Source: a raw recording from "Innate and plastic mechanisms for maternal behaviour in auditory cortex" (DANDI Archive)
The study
The authors image calcium in excitatory or inhibitory neurons of the auditory cortex of female mice while playing pure tones, recorded pup distress calls, and calls morphed in tempo. They ask how much of the cortex's sensitivity to pup calls is innate, and how experience with pups and oxytocin shape it.

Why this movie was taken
NV84 is a pup-naive virgin female (C57BL/6), never co-housed with pups, a control for hearing calls under the microscope on three consecutive days; this is day 2. Prototypical pup calls (most common interval between syllables; file label lists 71b, j6a, 61f) were played, but sound times are not stored. In vivo two-photon imaging of a calcium indicator (not named) in excitatory neurons; cells brighten as calcium rises with firing. One grey panel, about 0.26 s per frame, 0 to 59.14 s, an excerpt (raw frames 114-347 of 1220). Running mean of 3 frames (0.8 s) and slight spatial smoothing blur brief events; fixed contrast, gamma 0.85. No correction of motion or bleaching. Scale not recorded; picture may be rotated or mirrored. Not chosen for its content, so it may be uneventful.

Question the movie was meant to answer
Which excitatory neurons, if any, change brightness while prototypical calls are played to a pup-naive female, and how does activity vary between cells and over time?

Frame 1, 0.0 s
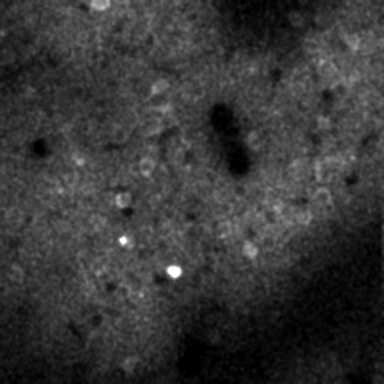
Excitatory neurons of a pup-naive female's auditory cortex lie here among their own dendrites and axons. When such a neuron fires, voltage-gated channels let calcium in; the indicator binds it and brightens within a fraction of a second, then dims over roughly a second or more as calcium is pumped out. Auditory input reaches these cells through thalamic and local cortical synapses, while inhibitory neurons, unlabelled here, normally keep responses sparse and brief. The experiment asks which cells prototypical pup calls can drive without maternal experience.

At this moment most of the population looks quiet. Several somata appear as faint rings, because the indicator fills the cytoplasm and is largely kept out of the nucleus, and they barely stand out from the diffuse glow of the neuropil. Blood vessels carry no indicator, so the elongated gap and probably several small dark spots mark vessels; the broad dark areas may be larger surface vessels shading the tissue below.

Two compact bodies are far brighter, one of them beside a dim soma. They could be strongly active neurons, but a filled, nucleus-free outline also fits indicator-overloaded or unhealthy cells, or autofluorescent material. A single frame cannot separate activity from resting brightness; only later changes can.

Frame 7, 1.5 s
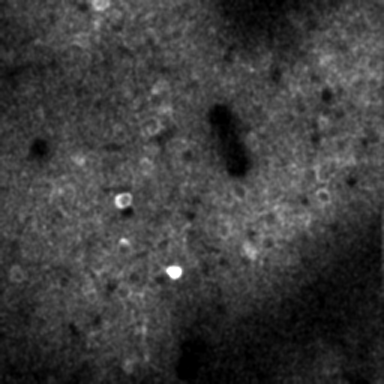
The local network enters a shared rise in activity, and one excitatory neuron, the ring-shaped cell against the small dark, probably vascular spot, most likely fires a burst within it. Its cytoplasm keeps a moderate resting brightness until about 1.3 s, then jumps by roughly half by 1.5 s while its nucleus stays darker, as expected when spikes open calcium channels in a healthy cell. From the same moment the neuropil brightens by about a tenth across the field. In visual cortex such neuropil signal reflects mainly the summed activity of many axons, dendrites and synapses (PMC5519560), so many fibres are probably active although few somata stand out. A call could have driven this, but so could spontaneous activity; without sound times the two cannot be told apart.

The smaller compact body fades steadily over these 1.5 s, and what remains is a cap on a dim soma. The tissue holds its position and texture, so calcium clearance is a likelier cause than movement. The larger body dims slightly by 1.0 s and is back at saturation by 1.5 s, so it may have joined in.

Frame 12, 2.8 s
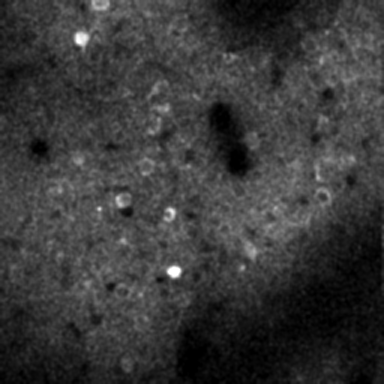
A population event crests here. The neuropil glow peaks near 2.0 s, about 15% above its earlier level, over the whole field. Vessel-shaded tissue brightens too, while the interior of the elongated vessel stays dark, so the extra light comes from the tissue, most likely calcium in many axons and dendrites, and not from stray light.

Several excitatory neurons fire within it, staggered by under a second. The first neuron peaks at 2.0 s and is nearly back to rest by 2.8 s, as expected if pumps clear calcium after one burst. The second neuron, near the upper edge, rises from the background by 1.8 s to about three times its resting level, together with thin processes, probably dendrites invaded by back-propagating spikes. These fade by 2.6 s while the soma is still bright; thin branches can clear calcium faster because they have more membrane per volume. A third cell, between the first neuron and the saturated body, becomes a bright ring from 2.0 to 2.8 s. Its neighbours keep their outlines, so firing is likelier than movement.

Most somata still show no burst of their own, and whether a call or spontaneous network activity started the event cannot be told.

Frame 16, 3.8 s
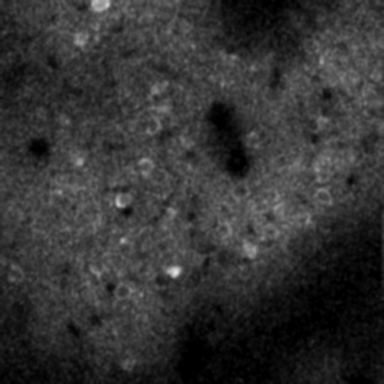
The network recovers from its shared event, with calcium probably being pumped out of several cells at once. The neuropil glow falls from nearly a tenth above its starting level to slightly below it by 3.8 s, so the faint rings of resting somata and some short processes stand out better among the lower cells. The second neuron drops from about two and a half times its resting level to a third above it. The third neuron's ring fades over the same second, at much the same pace. The tissue keeps its position and texture, so this parallel fall fits calcium extrusion after firing better than cells leaving the imaging plane, and supports the reading that the third neuron fired.

The saturated body also begins to dim and shows a lopsided outline, so its calcium may be falling as well, though saturation hides when the fall began. The first neuron is already back at its moderate resting brightness, with a crescent of cytoplasm on one side, which probably reflects how the plane cuts it and not calcium that stays raised.

No new burst appears, as though the event briefly left the network quieter than before; why it does so is not shown.

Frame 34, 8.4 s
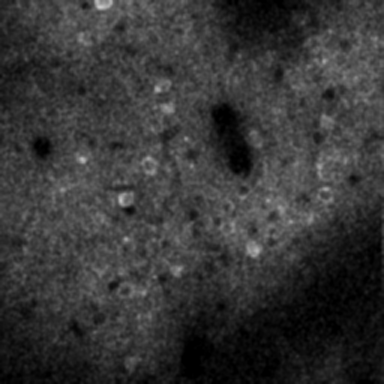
The brightest compact body finishes emptying its calcium while the rest of the population is quiet. Its fall, which began before 3.8 s, continues smoothly through 5.4 s and ends at a level only modestly above the neuropil, where it remains through 8.4 s. Pumps clearing a large load after strong firing would give this course over two to three seconds. The cell keeps its place and outline and the surrounding texture is steady, so loss of focus is unlikely to explain it. This weakens the early suspicion of an overloaded cell or autofluorescent debris, neither of which should dim this way.

The first neuron looks bright throughout, but it only hovers near the level it had before its burst, with a small bump around 4.5 s. It therefore seems to hold more indicator at rest than its neighbours, and its single burst at 1.5–2.0 s has cleared as expected.

The neuropil drifts back from just below its starting level to that level, and no other soma shows a clear, lasting rise. Nothing here looks like a population response, so if calls were played in these seconds they drove few visible cells strongly.

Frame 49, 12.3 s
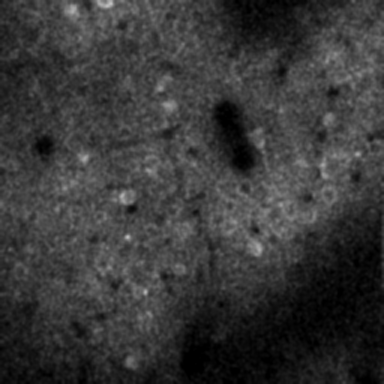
The clearest activity is in the small structure below the first neuron, which probably takes in calcium twice. It is faint at 8.4 s, brightens by 9.2 s, sags at 9.7 s, peaks again near 10.5 s and has faded by 11.8 s, while the first neuron's soma stays at rest. A dim patch beside it rises and falls with it, so it may be the brightest part of a neuron and not an isolated swelling. Two peaks without a matching change in the surrounding tissue fit two short bursts better than movement.

Farther off, a curved edge of cytoplasm or neurite and a thin process beside it brighten by about a third around 9.5 s and then fade, possibly a brief dendritic calcium rise.

From about 11.5 s the brain slides sideways by roughly a fifth of a soma diameter, carrying vessels and cells together. During this slide a cell at the upper edge begins to brighten at 12.0 s and is well above its resting level by 12.3 s, and the third neuron starts to rise too. Sideways movement does not explain gains confined to these cells, so they are probably beginning to fire. The quiet ring cell between them and the small structure keeps its brightness although its outline blurs.

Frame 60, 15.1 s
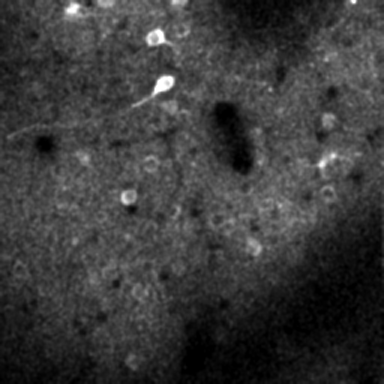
The population is active in two steps. By 12.8 s the cell at the upper edge and the crescent-shaped third neuron have both jumped to more than twice their resting level while the neuropil brightens by about a tenth. The third neuron then fades over about two seconds, a pace that fits calcium clearance; the edge cell stays bright, so it probably keeps firing.

The clearest event follows. Two excitatory neurons below the upper vessel-shaded area most likely fire strong bursts almost together. Between 14.6 and 15.1 s one goes from a faint outline, and the other from near invisibility, to intense rings. The lower one's tapering dendrite lights too, as back-propagating spikes would allow, and a long thin process in line with it may be its continuation. A curved neurite across the vessel and a small process against the vessel brighten at the same time, and the first neuron rises by about a third. The tissue is displaced but steady during the jump, so movement alone is unlikely. A shared input such as a call, or spontaneous network activity, could align these cells; most other somata show no burst of their own.

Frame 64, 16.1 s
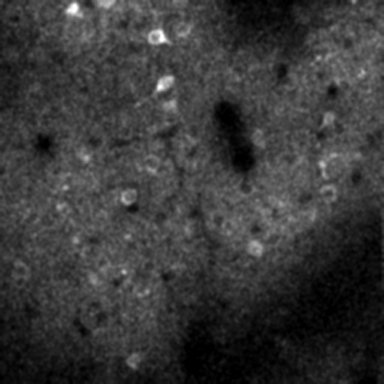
The two neurons that burst together are now recovering, with calcium probably being pumped out and neither cell showing a renewed rise. In the lower one, the long thin process is nearly gone by 15.6 s, the tapering dendrite by the soma thins to a trace by 16.1 s, and the soma dims last, leaving its nucleus-bearing shape still well above background. Thin branches clearing faster than the larger cell body would give this order, and it strengthens the link between process and soma without proving it. The upper neuron fades less, so it may have taken in more calcium or kept firing a little.

The curved neurite across the vessel breaks into dim fragments over the same second, consistent with a shared episode that has ended. Around 15.9 s, bright points replace rings among the lower somata, so a small depth shift probably contributes to the later fading there and perhaps elsewhere. The long process began fading before this. No further neurons clearly join, so recruitment remains sparse and brief.

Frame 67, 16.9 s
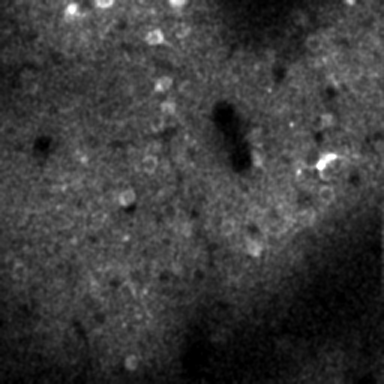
The curved neurite across the vessel most likely takes in a large new load of calcium, and a second, partial wave of activity accompanies it. Only dim fragments at 16.1 s, the neurite is bright by 16.4 s and near saturation by 16.6–16.9 s. A thin side process, a bead beyond it, another isolated point and the small process against the vessel brighten in the same half second, and the neuropil glow rises again. These could be dendrites of one or more cells, or a beaded axon active at the same time; the picture does not show which are joined. The thick part runs along the edge of a ring-shaped cell, so it may be a neurite passing that cell or part of the cell's own cytoplasm.

Of the two neurons that burst together, the lower keeps clearing, while the upper pauses in its fall at 16.4 s before dropping again. The bright cell at the upper edge climbs back toward its peak by 16.6 s. Modest extra firing would explain both. The earlier shared episode may therefore have a weaker sequel in which only some members take part. The brain slides back part of the way meanwhile, but a sideways move hardly explains such strong, local rises.

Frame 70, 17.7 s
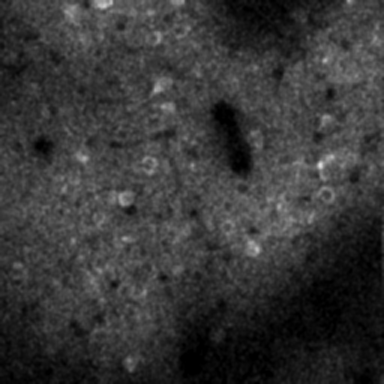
The shared episode ends, and calcium is probably cleared from all its members together. The curved neurite dims step by step from near saturation at 16.9 s to a small bright spot by 17.7 s, and its bead and thin side process nearly vanish by 17.2 s; thin parts emptying first fits extrusion through a larger share of membrane, as modelling of neocortical dendrites and spines supports (PMC2034355). Over the same 0.8 s the process against the vessel loses most of its signal, the bright cell at the upper edge falls from about three times its resting level to under twice, and the upper of the two burst neurons drops to a faint ring. The lower keeps a dim, tapered soma, having started its decline earlier.

As the glare falls, the neurite's remaining signal follows the edge of the adjoining ring, so part of it could be that cell's own cytoplasm.

The brain moves only slightly sideways and its texture is steady, so movement may help fine points to disappear but does not account for several cells fading at once. No clear new firing begins, and the population is close to rest again.

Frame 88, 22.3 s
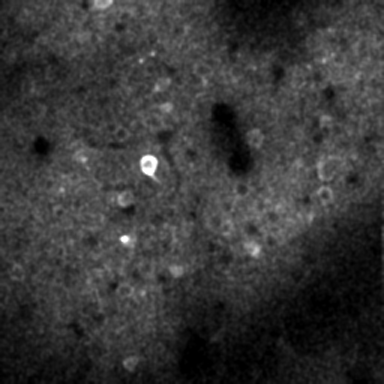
Excitatory neurons fire here in small, partly shared groups. From 17.9 s the compact cell in the lower tissue and the small structure below the first neuron brighten together: the compact cell, nearly invisible at 17.7 s, saturates by 18.4 s, and the small structure nearly doubles over the same half second. The compact cell then fades to a dim body by 20.0 s at a fixed shape and position, which fits calcium extrusion. The small structure stays raised, dipping around 20 s, and a faint halo suggests that it belongs to a soma. Neighbouring rings and vessels barely change, so a common input to these two cells is plausible, though one coincidence may be chance.

By 22.3 s the quiet ring cell between the first neuron and the earlier burst pair blazes, within 0.8 s of looking ordinary. Its nucleus stays darker and a short tapering process lights with the soma, as back-propagating spikes would produce. The small structure climbs again with it, while the compact cell rises only slightly.

Near the burst pair, small points flare around 20.2–21.8 s and mostly fade, possibly beads of an active axon or cut dendrites. Calls cannot be assigned as the cause of any of this.

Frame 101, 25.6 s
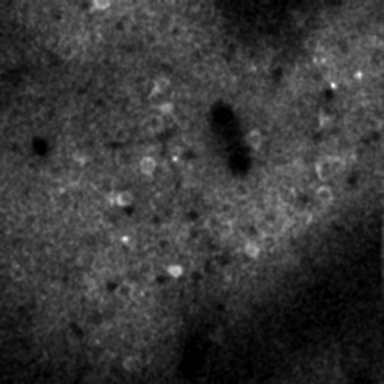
The ring cell that blazed at 22.3 s now clears its calcium, and the compact lower cell most likely fires again. The ring cell's process is nearly gone by 23.3 s, while its soma falls steeply until 24.1 s and then slowly to a faint ring by 25.6 s. It keeps its place and outline, so extrusion after a burst explains this better than movement. The small structure below the first neuron behaves differently: it holds near its peak until about 24.5 s and only then fades, so its cell probably kept firing for two seconds.

Beside the first neuron, thin branches converging on a bright point appear abruptly at 23.3 s and mostly fade by 24.1 s, leaving a dim patch. They are probably dendrites of the neighbouring soma briefly taking in calcium, with little change in the first neuron itself.

The compact cell, dim through 25.1 s, brightens clearly by 25.6 s. It sits exactly where the cell that saturated at 18.4 s did, so it can be recruited repeatedly. Small points across the vessel flare at the same time, possibly axonal swellings or cut dendrites. Most somata stay unchanged, so firing remains sparse and its cause unknown.

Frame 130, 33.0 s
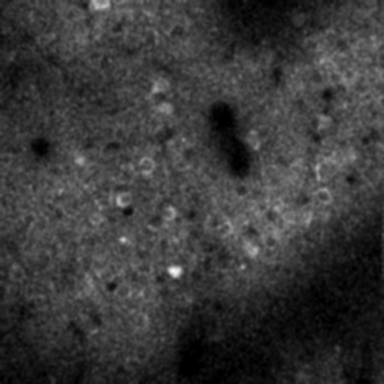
The compact lower neuron most likely fires two further strong bursts. It saturates by 26.1 s, falls smoothly until it is almost lost in the neuropil at 30.5 s, then saturates again by 31.7 s and is dimming at 33.0 s. It returns to the same place and shape while its neighbours stay ordinary, so calcium entry and clearance explain this better than movement. It also matches the body saturated at the start, and its near-complete recovery argues against an overloaded or dying cell. The small structure below the first neuron brightens about half a second after the second burst, peaking near 32.4 s.

Between these bursts a different set of cells is active. Around 29.2 s the process against the vessel triples, the two isolated points that lit at 16.9 s flare again, the cell at the upper edge rises by half, and the neuropil above brightens. The curved neurite does not join, so those points probably belong to another axon or dendrite.

During the 31.7 s burst a beaded process below the compact neuron lights and is gone by 33.0 s; no similar line accompanies the earlier burst. By 33.0 s the crescent-shaped third neuron emerges as the neuropil glow rises slightly, so it is probably firing. Calls or spontaneous bursting could drive all of this.

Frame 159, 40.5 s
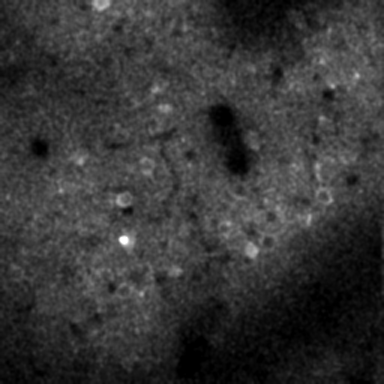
The small structure below the first neuron most likely undergoes two strong calcium episodes, and the compact lower neuron takes a weaker part in both. The small structure dims by 34.3 s, saturates by 35.6 s, sinks to near its resting level by 37.9 s, then saturates again by 38.9 s and stays bright at 40.5 s. A tapered body beside it lights during both peaks, too lopsided to be simple glare, so this is probably part of a pyramidal-shaped excitatory neuron, perhaps a thick dendrite crossing the plane against its soma. The compact neuron, nearly cleared by 34.3 s, rises by about 40% from 34.8 s and by about 60% at 38.4–38.7 s, starting within a third of a second of each episode. Shared input may thus reach both cells, with different strength. The first neuron and nearby vessel barely change, so movement is unlikely.

At 33.3–33.8 s the crescent-shaped third neuron peaks, together with a soma beside the lower shaded area that more than doubles, as the neuropil glow rises by several per cent; both fade by about 34.6 s, as after a brief burst. Beneath the upper vessel-shaded area, a ring and thin process appear at 39.2 s and fade by 40.5 s, probably another short burst.

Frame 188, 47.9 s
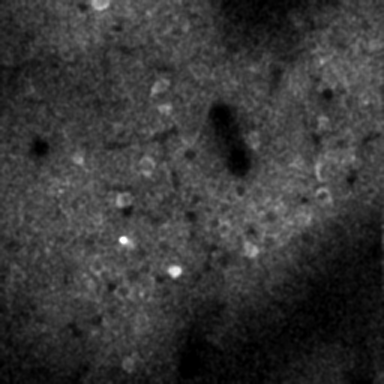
Two excitatory neurons dominate the activity, each bursting repeatedly, with partly shared timing. The compact lower neuron starts to rise at 41.5 s, doubles by 42.2 s, dims through 44.0 s, then saturates by 45.3–45.6 s; it has lost part of that load by 47.1 s and is edging up again at 47.9 s. The later burst probably reflects more spikes or a longer train, so calcium enters faster than pumps remove it.

The small structure below the first neuron is already on a bright plateau with its tapered body when the compact neuron rises at 42 s. It then sinks to a faint point by 45.1 s, begins to climb about half a second after the compact neuron's onset, and saturates by 46.6 s. The frame averaging blurs so short a lag, but the pattern fits a common drive that reaches the two cells with different delay or strength better than wholly separate timing. Both keep their places while the first neuron and quiet ring cell barely change, so movement is unlikely.

Point-like neurites flare briefly at 45.3 s and, across the vessel, at 46.6 s, perhaps active axons. The compact neuron's rises have come every 3.3–3.8 s since 31 s. A repeated sound or an internal rhythm could set such a pace, and the movie cannot say which.

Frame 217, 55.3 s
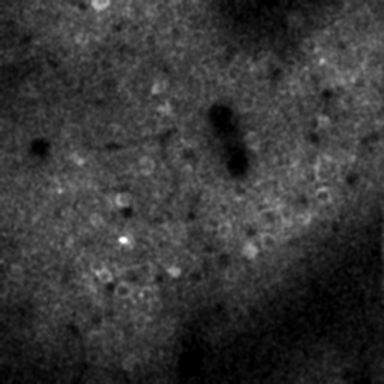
Excitatory firing becomes briefly more widespread around 51.7 s. The compact lower neuron is re-excited before it has cleared its calcium: it rises from 48.1 s, saturates by 49.2 s, barely dips, and surges again from 51.2 s. The small structure below the first neuron ignores the first of these rises, fading from 48 to 50.7 s, but flares with the second. In the same second a cell near the upper edge more than triples and lights a thin process, a neurite below the upper vessel-shaded area doubles about half a second later, and rings and processes beside the lower shaded area brighten by about half, all mostly fading by 54.0 s. The tissue barely moves and the neuropil rises by only a few per cent, so this is recruitment of a handful of cells. Shared input from a call or spontaneous network activity is plausible, though chance overlap remains possible.

The two dominant cells then diverge: the compact neuron dims steadily to a modest body by 55.3 s, as extrusion would produce, while the small structure flares again from 54.0 s. The second neuron near the upper edge also rises modestly at 54 s. At 55.3 s a spiky-edged soma among the lower cells brightens while its neighbours and the tissue texture stay steady, so brief firing is likelier than refocusing.

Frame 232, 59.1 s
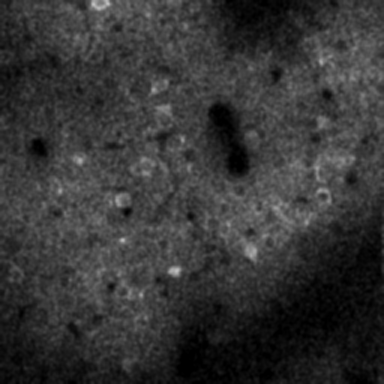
The two repeatedly active neurons part ways again. The small structure below the first neuron ends its burst: it is bright through 55.8 s, falls steeply by 56.6 s, and then declines slowly to a faint point by 59.1 s, while its halo disappears early. Pumps clearing a large calcium load, with no new spikes adding to it, would give this course. The compact lower neuron sinks smoothly almost into the neuropil by 57.3 s, as deep as after its earlier bursts, then rises from 57.9 s and is about 40% above rest at 59.1 s. It is probably firing again, more modestly than before. The tissue hardly moves, so focus is not needed to explain the dip.

Around 56 s a small separate set of structures lights together. The two points across the vessel that flared at 16.9 and 29.2 s do so again, the lower cell of the earlier burst pair rises by about a third, and the neuropil above brightens by several per cent. The repeated pairing of the points suggests one axon or dendrite, or two driven in common. The spiky-edged soma fades within half a second, as after a weak burst.

The excerpt ends with recurrent firing in a few excitatory cells; without sound times, none of it can be credited to calls.

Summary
Excitatory neurons in auditory cortex integrate thalamic and cortical input. Their spikes open calcium channels, the indicator brightens, and pumps then restore resting calcium over about a second or more. Here strong somatic firing stayed limited to a few cells at a time, but it was not always independent. At 1.3–3 s the neuropil brightened by about 15% across the field while the vessel interior stayed dark, and at least three neurons fired within it. A smaller wave at 12–17 s held a cell at the upper edge, the third neuron, a burst pair (14.6–15.1 s) and a curved neurite (16.4–16.9 s). A ring cell burst once at 22.3 s.

Two cells were active repeatedly. The compact lower neuron was saturated at the start, peaked strongly near 18.4, 26.6, 32.0, 45.8, 49.4 and 51.5 s, and more weakly near 35.1, 38.7 and 42.2 s. The small structure below the first neuron, probably part of a soma, peaked near 9.2, 10.5, 18.4, 22–24, 32.4, 35.8, 39–42, 46.6, 51.7 and 54.8 s. Both are also bright in other recordings of this mouse, so debris is unlikely. The brain slid sideways mainly between 8 and 18 s, by up to a quarter of a soma; otherwise it was steady, so most brightness changes are activity.

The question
The movie answers this partly. It shows which cells changed and when, but not whether calls drove them, because sound times are missing. The strongest evidence is the compact neuron, which returns to the same place and shape and empties between bursts. The burst pair, the curved neurite, the ring cell and the three neurons near 2 s are also clear. Most somata showed no comparable change, and active cells differed in strength and recurrence. Neuropil waves of up to about a tenth also occur in other recordings, including one of this mouse hearing tones, so such waves are not specific to calls. Saturation hides true peaks, and one virgin female cannot reveal an effect of experience.

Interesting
1. From 31 to 51 s the compact neuron's seven successive rises begin 3.0–3.8 s apart. A repeated sound could pace it, or intrinsic or network bursting could. I am confident of the spacing, but it was noticed afterwards and its cause is unknown. Aligning traces to sound times, with silent trials and cell-attached recording, would separate these.

2. The two recurrent cells share some onsets: 6 of 11 rises of the compact neuron begin within 0.75 s of a rise in the small structure, where about 3 are expected by chance. Shared input of different strength is plausible; confidence is low to moderate. Longer recordings, with pupil and running tracked, would test coupling and arousal.

3. Two isolated points and a process beside the vessel flare together at 16.9 and 29.4 s, and the points again at 56.3 s, while the curved neurite joins only the first time. They may be one axon or dendrite. Fast volumetric imaging with a sparse structural label would trace the parent cells.

